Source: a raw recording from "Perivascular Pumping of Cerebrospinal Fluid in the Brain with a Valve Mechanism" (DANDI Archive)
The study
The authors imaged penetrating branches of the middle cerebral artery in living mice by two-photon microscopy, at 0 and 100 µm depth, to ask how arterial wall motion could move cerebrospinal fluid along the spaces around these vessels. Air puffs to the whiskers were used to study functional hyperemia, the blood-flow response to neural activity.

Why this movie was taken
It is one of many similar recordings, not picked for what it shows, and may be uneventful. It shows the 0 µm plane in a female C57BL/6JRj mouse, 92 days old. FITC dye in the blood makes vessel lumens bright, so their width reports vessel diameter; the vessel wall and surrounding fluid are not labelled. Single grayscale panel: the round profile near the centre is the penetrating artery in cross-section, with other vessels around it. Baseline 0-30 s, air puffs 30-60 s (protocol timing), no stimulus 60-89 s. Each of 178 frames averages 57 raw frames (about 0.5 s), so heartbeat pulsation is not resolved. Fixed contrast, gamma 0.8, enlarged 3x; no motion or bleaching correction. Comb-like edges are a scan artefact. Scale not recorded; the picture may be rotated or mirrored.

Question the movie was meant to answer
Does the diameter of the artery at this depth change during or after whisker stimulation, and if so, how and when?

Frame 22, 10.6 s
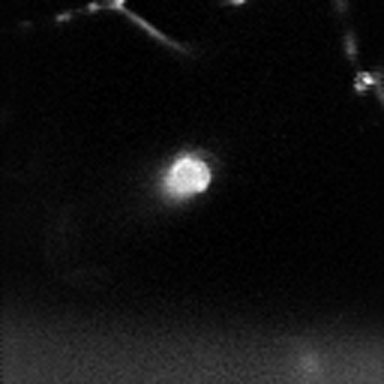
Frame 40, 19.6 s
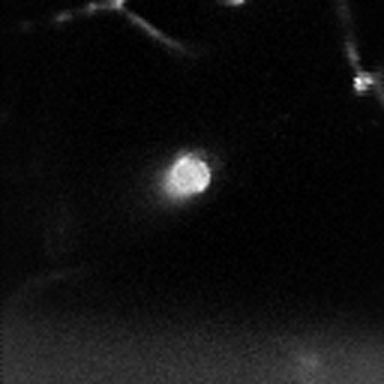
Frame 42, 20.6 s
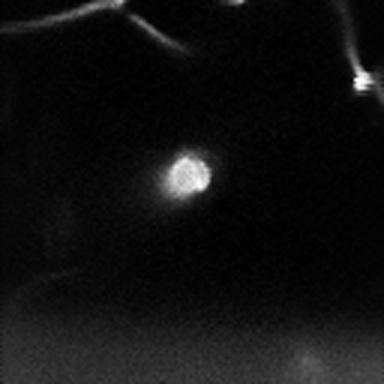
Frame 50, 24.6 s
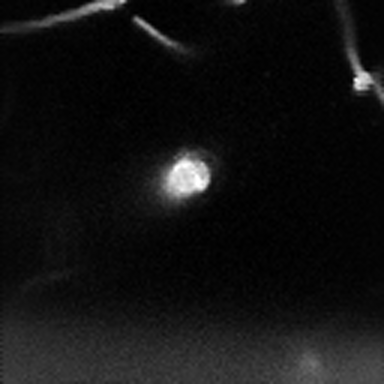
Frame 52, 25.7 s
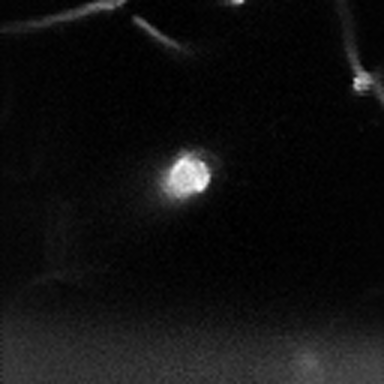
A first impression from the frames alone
Flow appears to swap between two daughter branches: one arm clears as its sister is cut off. Seen: the beaded arm holds fixed plasma beads until 19.6 s and is a smooth line from 20.1 s. The mouth of the sister arm dims from about 18.6 s and is cut off by 21.1 s. The sister begins to fail about 1.5 s before its partner clears. Known: FITC stays in plasma, and packed blood cells appear dark. Inference: a slow cell or cell train at the branch point may have moved from one mouth into the other, freeing the first arm and plugging the second. Alternatively, the restart pushed packed cells into the sister arm. The fork would then act as a switch set by where cells lodge, with no visible change in the artery's width.

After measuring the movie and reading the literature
Capillaries restart together; side branch was already slow
In one recording, two small brain vessels on opposite sides of the picture started flowing again within the same half second, and a side branch that already seemed nearly still became blocked at its entrance, which looks like a shared restart and not like flow swapping between the two arms of a fork.

The decisive test, following cells through the fork in unaveraged frames, could not be run: each displayed frame averages 57. Averaging cannot create the beads' disappearance or the two vessels' shared timing, but it hides single cells and any order finer than about 0.5 s, and the crop hides the parent vessel. This is one event in one mouse.

In the first seconds, blood in a thin vessel at the top left slows and stops: plasma beads between dark cells drift away from a fork and halt by about frame 10. By frame 41 (20.1 s) this arm is a smooth line, as averaged flowing blood should look. Over frames 40-43 the mouth of its sister goes dark, leaving a bright column with a sharp end. Both halves of the first reader's picture are real; the artery neither moves nor widens.

The swap reading is not supported. First, the sister does not fail earlier: the whole field dims at frames 39-41, and relative to its own middle the mouth departs only at frame 40, like its partner. Second, another beaded vessel over 200 px away clears at the same moment, 37% in frame 40 and 93% in frame 41, so 2 of 2 beaded vessels restart together. Four of five other regions show no such step, so a field-wide event is not shown. Third, a dark gap inside the sister moves about 5 px in 20 s, towards the fork: little visible flow to give up.

A third recording of the same field tests the switch. The sister's mouth closes 13 times and opens 13 times, and the left arm beyond the fork never stops. Against full independence, the root of the left arm becomes relatively brighter at closings and dimmer at openings (9 of 13 and 11 of 13; p < 0.006), so the arms do share cells and plasma at the mouth. That is coupling, not on-off switching. No multi-vessel restart occurred in the other five movies.

The best account is a stall common to two vessels that ended at 19.6-20.1 s, before any puff, with blood cells then carried into a nearly still branch. The common cause and the cells' route are inferred.

Stalls, their effects on neighbours, and cells lingering at forks are known; the nearest opened paper, PMC8421069, simulates how one block alters neighbours. What is left is a timed example of release and re-plugging together. The source paper (PMC10509587) could not be opened; its record concerns arteries and CSF only.

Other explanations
1. Flow or cell switch at the branch point (reader's main idea), about 12%. For: adjacent, overlapping changes; in rec 3 the root of the left arm responds to plugging of the sister. Against: right vessel clears at the same time; no sister lead after normalisation; sister had no visible flow to lose; 0 of 13 rec 3 openings or closings stop or restart the left arm. Not testable here: a cell crossing the fork, because raw frames are not available.
2. A cell or train blocking the common parent just above the picture moved on and lodged in the sister mouth, about 17%. For: slow daughters beforehand, plug appears at release. Against: needs the parent also to serve the right vessel; parent out of view.
3. Coincidence of independent events, about 5%. One event only, so its chance cannot be estimated well; both vessels' main clearing steps fall in frames 40-41 of 178.
4. Focus, motion, brightness or splice artefact, about 1%. For: a real dimming at frames 39-41 created the apparent early fall. Against: artery steady to 0.15 px; beads and gaps change pattern, not just brightness.
5. Whisker puffs: excluded by protocol timing (10 s too early). Body movement, breathing or blood pressure were not recorded and remain possible triggers of the shared restart.

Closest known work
Nearest opened: PMC8421069 (passages): simulated single-capillary occlusions slow or reverse flow in neighbouring capillaries up and downstream. Same = one block affecting several vessels; differs = simulation, time-averaged, no recorded release. It cites in vivo single-capillary occlusion with slowing and reversal downstream (Nishimura 2006, not opened).
PMC10495839 (opened, passages): transient stalls in many cortical capillaries at once by two-photon; same = spontaneous stall and resumption; differs = the passages read did not cover synchronous release or a fork.
PMC12340613 (opened, passages): brief cortical stalls and oxygen; discusses effects on nearby capillaries through flow and phase separation.
PMC13351919 (opened, passages): red cells linger at bifurcations and alter partitioning in vivo; differs = flowing vessels, no stall release.
PMC8962364 (opened, passages): stalled and re-stalled segments; no fork dynamics in passages read.
PMC6750893 (abstract only): red cells bias outflow velocities at divergent capillary bifurcations towards equality.
Left as new: only the single timed example of two vessels restarting together as a side branch's mouth plugs.

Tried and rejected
Early sister failure at 18.6 s: vanished after normalising. My first claim that rec 3 plugging is independent of the left arm: rejected. A whole-arm contrast test was positive (closing +0.028, p < 0.006; opening -0.021, p 0.01); it traces to the root beside the fork, and windows 40-90 and 40-95 show nothing (p 0.42-0.70). Right vessel in rec 3: no mean response (p 0.42-0.82), one of four tests at p 0.03 (contrast at openings), uncorrected. Brightness fluctuation as a flow test: sister residual CV 0.051 before, 0.063 after, flowing left arm 0.113, stationary bead 0.052; consistent with a still sister but weak. Width not decisive: 6.5 px before, 6.0 after. Single-frame bead-peak tracking of the right vessel unreliable; centroid used.

